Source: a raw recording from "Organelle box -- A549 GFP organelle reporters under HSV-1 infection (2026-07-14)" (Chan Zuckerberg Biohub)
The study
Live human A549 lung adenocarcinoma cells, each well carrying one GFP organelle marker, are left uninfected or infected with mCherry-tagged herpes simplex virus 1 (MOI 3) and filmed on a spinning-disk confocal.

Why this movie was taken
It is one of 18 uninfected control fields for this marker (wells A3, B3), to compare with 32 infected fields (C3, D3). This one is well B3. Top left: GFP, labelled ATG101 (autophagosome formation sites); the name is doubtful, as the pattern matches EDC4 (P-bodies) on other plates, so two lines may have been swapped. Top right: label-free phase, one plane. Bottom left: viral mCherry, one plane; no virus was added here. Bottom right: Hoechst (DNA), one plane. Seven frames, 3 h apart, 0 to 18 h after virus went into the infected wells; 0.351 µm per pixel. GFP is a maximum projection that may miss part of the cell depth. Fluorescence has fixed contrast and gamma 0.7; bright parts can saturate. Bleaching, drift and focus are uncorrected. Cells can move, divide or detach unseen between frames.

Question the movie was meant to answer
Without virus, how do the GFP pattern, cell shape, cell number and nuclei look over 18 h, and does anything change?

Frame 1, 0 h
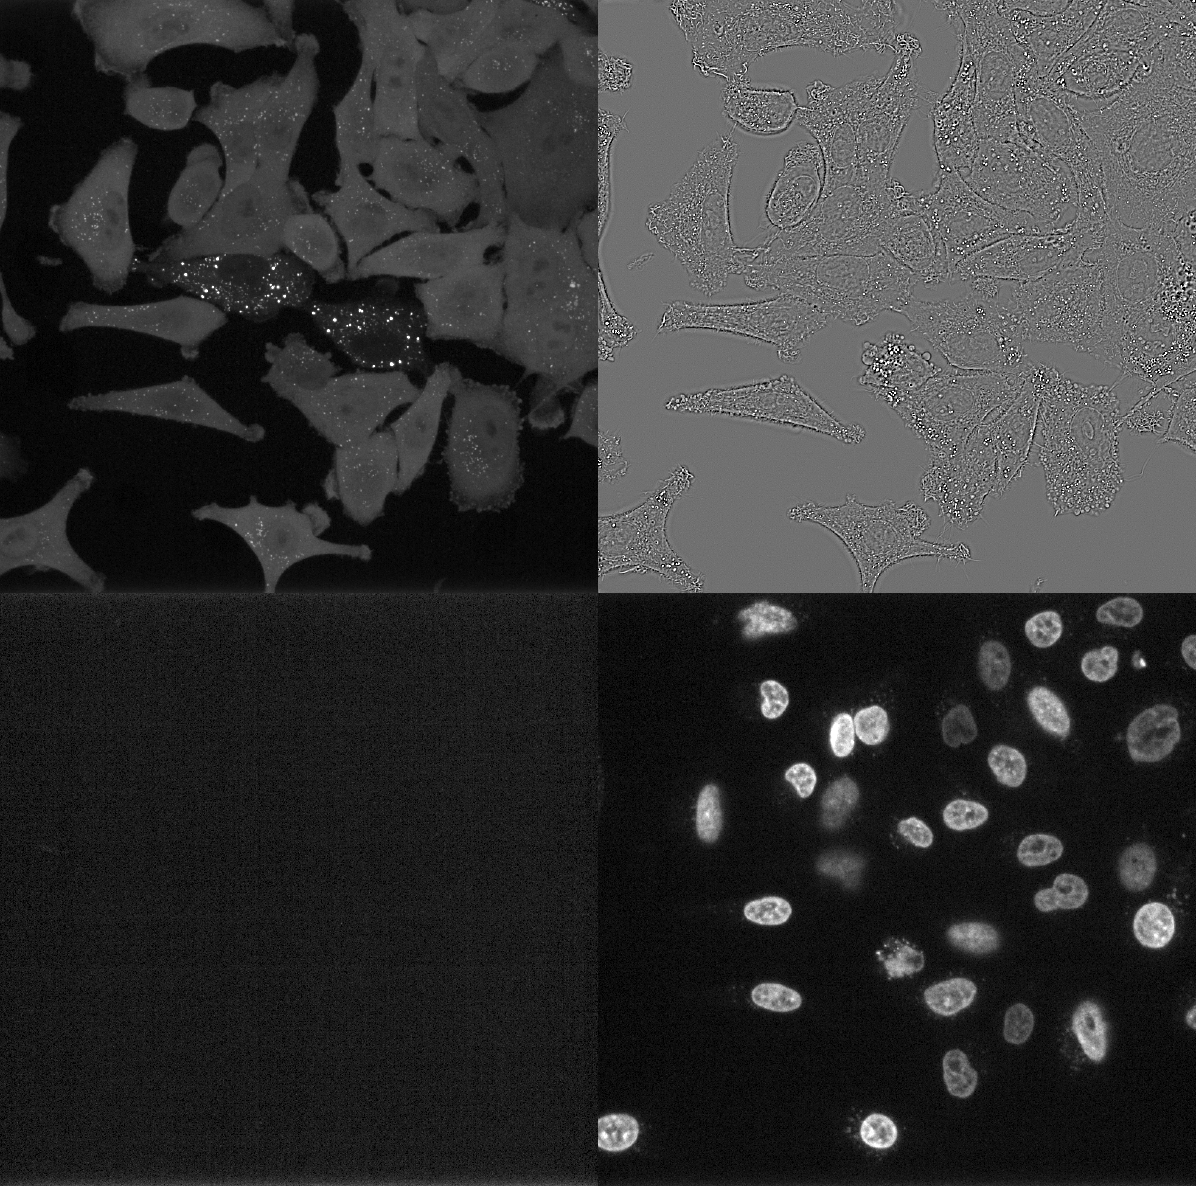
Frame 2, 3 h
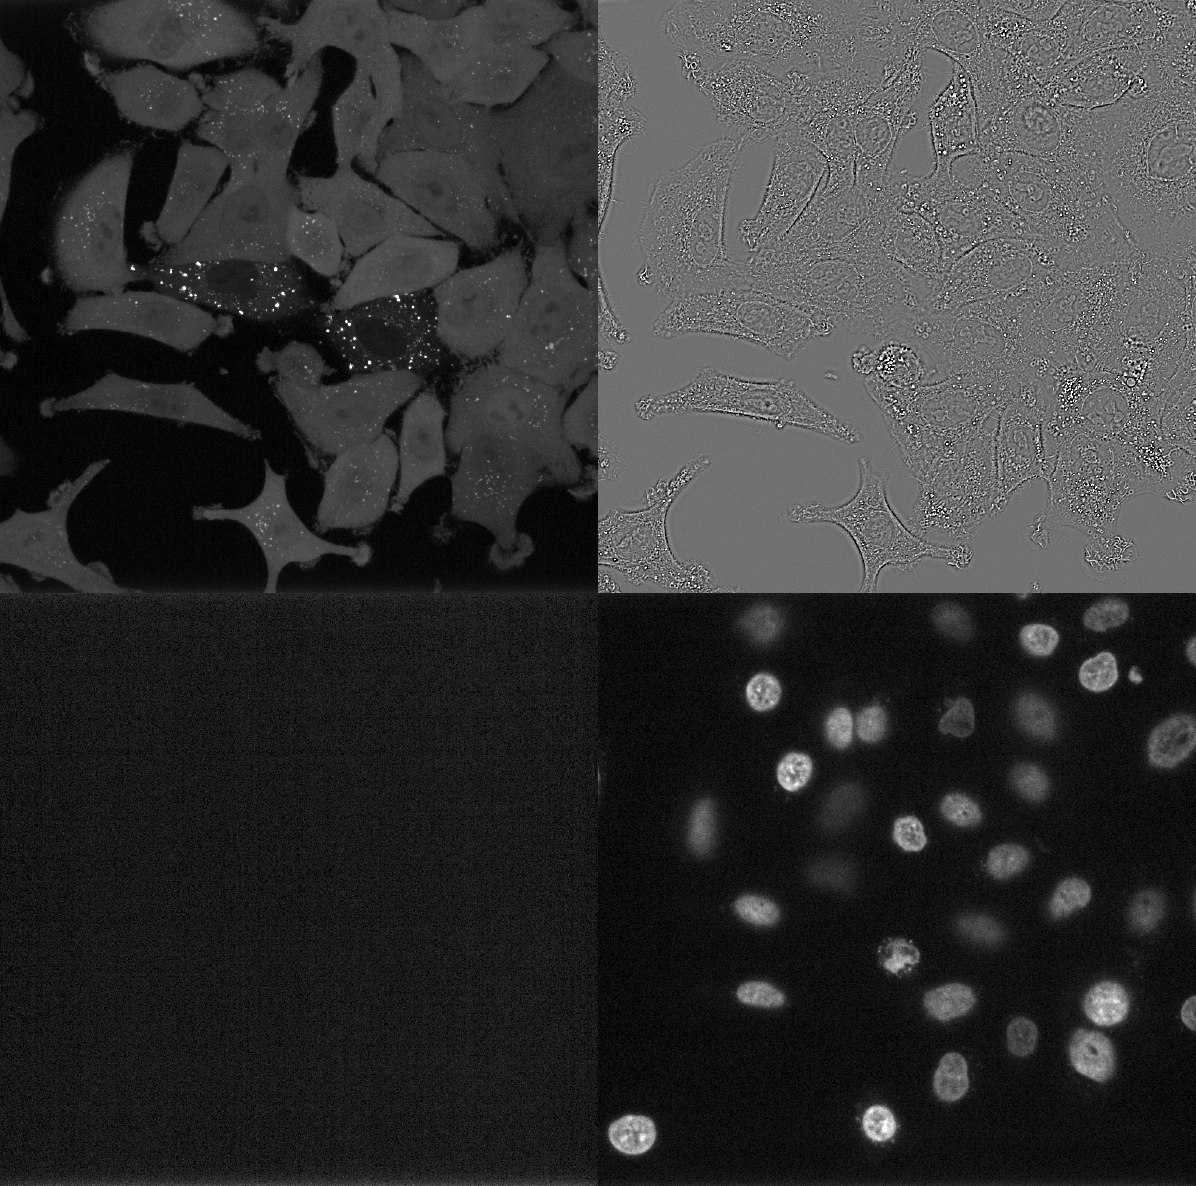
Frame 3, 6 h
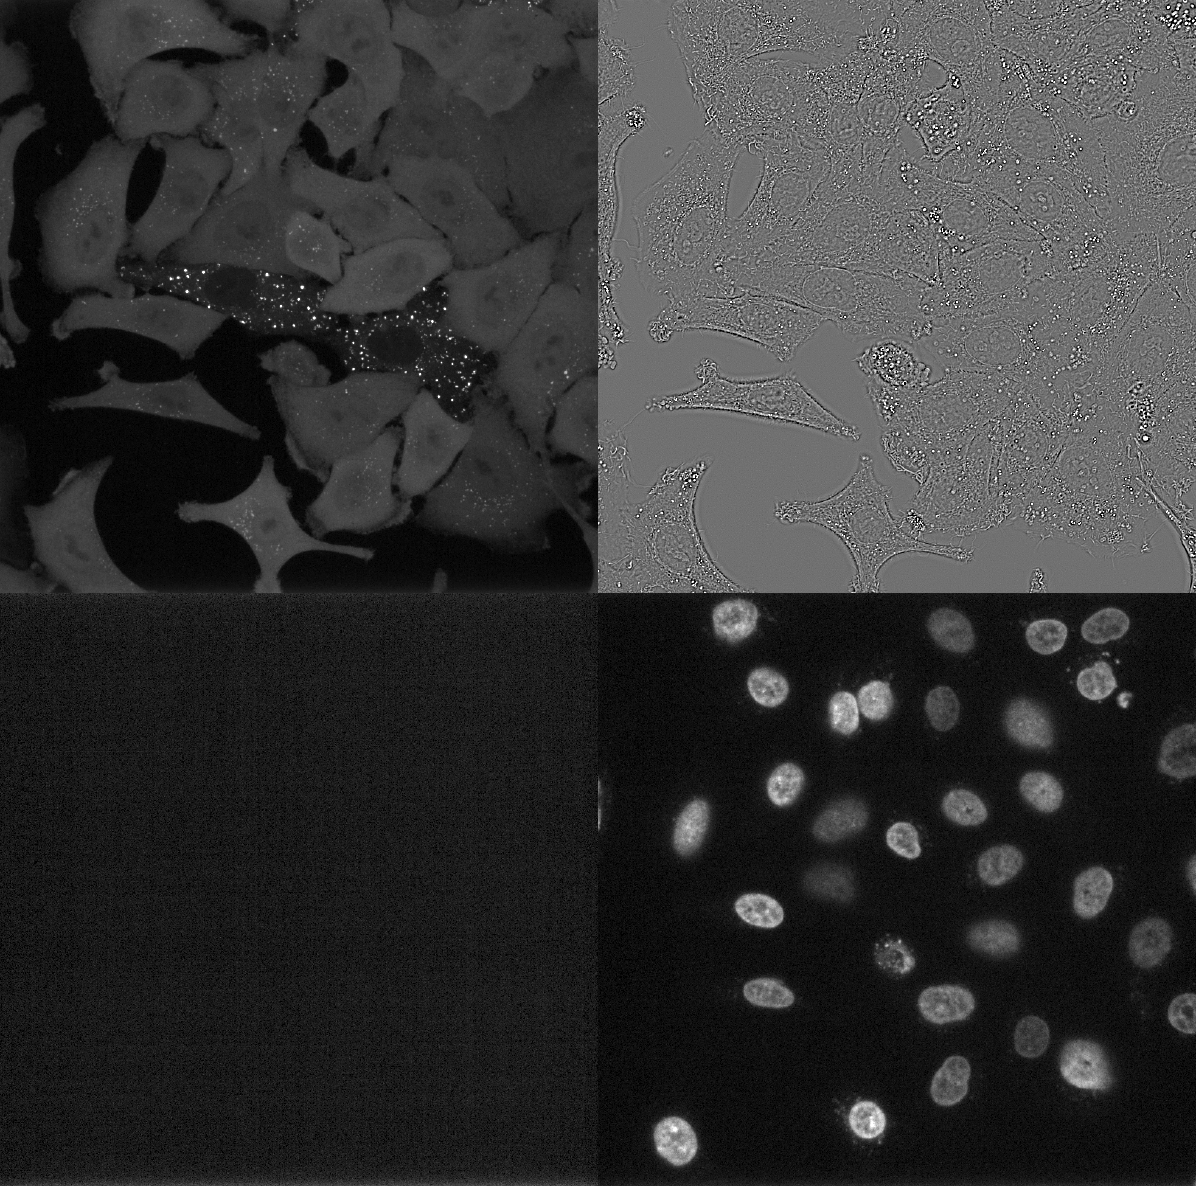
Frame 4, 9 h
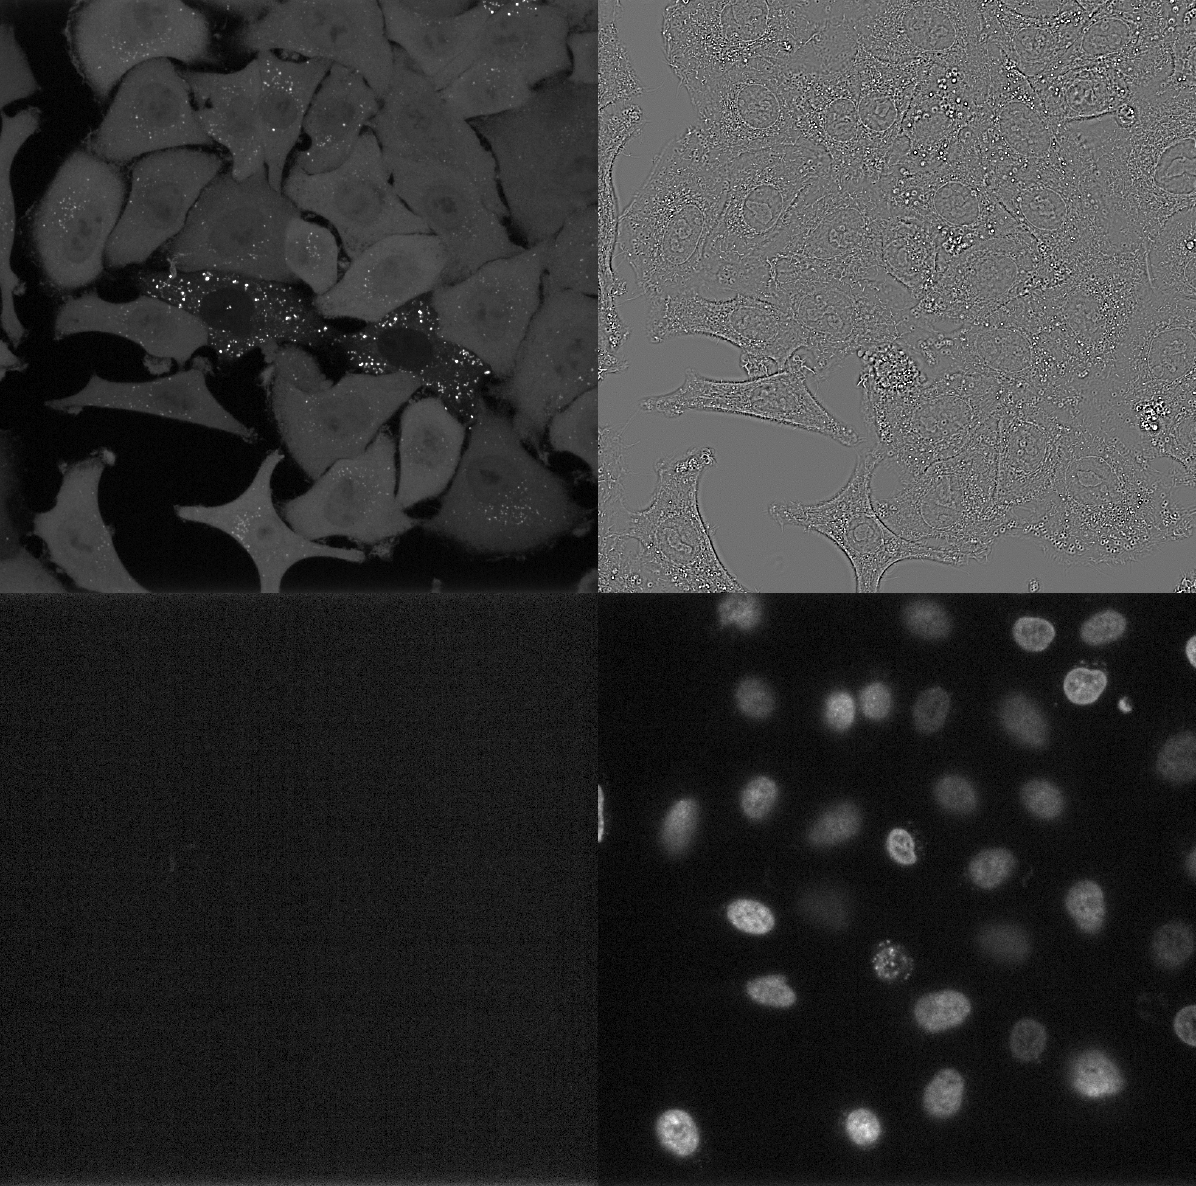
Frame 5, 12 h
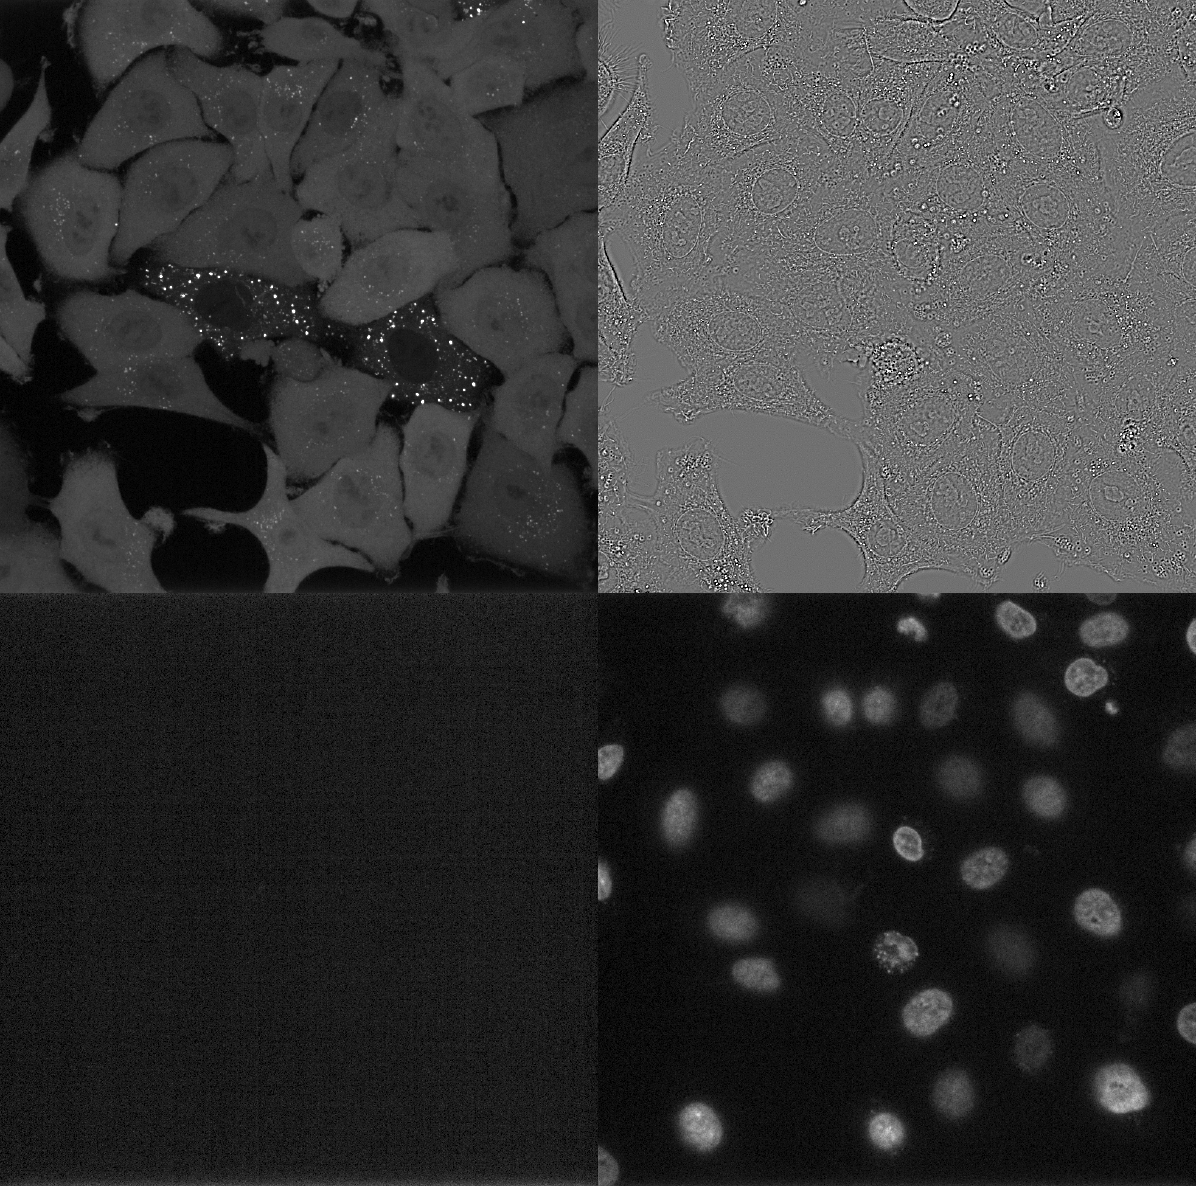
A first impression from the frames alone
A punctate, nucleus-excluded marker state lasts 15 h and passes to all four daughters. Seen: two neighbouring cells keep many large bright puncta and dark nuclei from 0 to 15 h, no ordinary cell converts, and after both divide all four daughters have the same pattern. Known: P-bodies disperse in mitosis and re-form, and their number is not remembered through division in U2OS cells (PMC3534667), so inheritance argues against a passing stress state. Inference: the cells carry a stable difference (expression level, tag junction, clone or line). Their adjacency and division within the same 3 h suggest they may be sisters.

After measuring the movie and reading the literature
Possible stray cells from another reporter line
A few bright-spotted, dark-nucleus cells (six of 139 measured at the start in four uninfected fields) keep that look, and all six apparent daughters have it too; the likeliest but untested reason is that they come from a different tagged cell line.

What cannot be settled comes first. No EDC4, ATG101 or ATP1B3 reference well was available and nothing was genotyped, so the cause below is inferred. The cells themselves are plainly there.

In this uninfected field two neighbouring cells carry many bright GFP puncta, with nuclei and cytoplasm dimmer than in the cells around them. Their nuclear GFP is 34–52 (median 38) against a median of 130, and the nucleus/cytoplasm ratio is 0.64 against 0.93. They keep this from 0 to 15 h. By 18 h there are four smaller punctate cells, the right pair with compact nuclei of about half the mother's area. Mitosis was not filmed, so parentage is inferred.

Field A3_5 has one such cell, replaced by two from 9 h. Field A3_8 has three for 18 h. Field B3_6 has none that is clear. Together, 6 of 139 nuclei at 0 h belong to the class, and six of six apparent daughters from three divisions have it. The two infected movies have 0 of 69, which is uninformative (p = 0.18).

No convincing conversion was found. Among 742 frame-to-frame links there were four nominal switches from two cells: a dim cell grazing the cut-off, and one whose puncta reading dipped once although it looks punctate throughout.

The maximum projection and saturation affect the numbers, since saturated puncta are underestimated and nuclear readings can include cytoplasm above or below. They should not create the class, because neighbours in the same frame differ. Punctate cells have less sharp Hoechst, but other nuclei with dim Hoechst keep a ratio of 0.93.

The first reader's stable difference is supported within this 18 h window. The likeliest form is a different reporter line, at about 65%. The record lists EDC4, ATG101 and ATP1B3 lines. Cytoplasmic puncta with a dark nucleus fit EDC4, which was not detected in the nucleus unless forced there (PMC9987799). One infected field also holds a single very bright cell with filopodia, reminiscent of a membrane marker.

Against this, dim and intermediate cells exist, so nuclear GFP alone does not separate the classes. A variant within one tagged pool remains at about 25% (PMC11037917). A heritable condensate state of the same protein is not excluded. The nearest paper opened, PMC3534667, concerns P-body numbers within one line and does not decide. That the two cells are sisters cannot be tested.

The use of this finding is quality control: field-averaged puncta measurements should be screened for these cells.

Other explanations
1. Variant within one tagged pool (tag junction, off-target tag, expression level): about 25%. For: wide brightness range among ordinary cells, dim and intermediate cells, and tagged clones can have diverse genotypes (PMC11037917). Against: the clear intermediates keep ratios of 0.85–0.93, and it does not explain the bright-edged C3_3 cell.
2. Heritable non-genetic state of the same tagged protein: about 7%. For: six of six apparent daughters. Against: GFP including puncta is lower in punctate cells (medians 93 against 141, 82 against 106, 71 against 99 in B3_8, A3_5, A3_8), so simple movement into puncta does not explain it. Saturation and projection weaken this test.
3. Transient stress or cell-cycle state: about 2%. It lasts 15–18 h and is present after division.
4. Imaging artefact: about 1%. Neighbours in the same frame differ, and dim-Hoechst nuclei of other cells keep ratio 0.93.
Sisterhood of the two cells cannot be tested: nothing was filmed before 0 h.

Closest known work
Nearest paper opened: PMC3534667 (passages read). Live GFP-Dcp1a imaging shows P-bodies vanish before mitosis and reassemble during cytokinesis, with no memory of their number. Same: many puncta are present in cells with compact nuclei soon after division. Different: it counts bodies within one line, not two cell classes, and neither shows nor excludes inheritance of a class. Left as new: only the sighting of this minority class in these wells, of unproven cause.
PMC9987799 (passages read): EDC4 without an added nuclear signal was not detected in the nucleus. Fits the dark nuclei; does not address mixed populations.
PMC11037917 (passages read): split-mNeonGreen clones have diverse genotypes. Supports rival 1; iPS cells, and this pattern was not in the passages read.
PMC12346671 (abstract only): random integration gives false-positive cells in knock-in work.
PMC5249119 (abstract only): cross-contamination between tumour cell lines is common; not about sister reporter lines.

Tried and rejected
- Nuclear GFP alone as a class marker: rejected, because dim cells with weak puncta overlap it in A3_5, A3_8 and B3_6.
- Focus as the cause: Hoechst is less sharp in punctate cells in all four uninfected movies, but 116 other nuclei with dim Hoechst keep ratio 0.93.
- Conversion test: 742 frame-to-frame links gave 4 nominal switches from 2 cells, one a threshold case and one contradicted by eye.
- Field overlap: strip matching gave 0.29–0.64 with no consistent match for the pairs compared; no positive control.
- Absence from infected wells: 0/69 against 6/139, p = 0.18, not informative.
- Counting errors: the cut-off missed one of the four daughters, passed a B3_6 intermediate cell and a small C3_3 object, and in A3_5 at 9 h counted one elongated nucleus twice.
- Searches on mis-integrated tags and heritable P-body states found no paper showing this pattern.

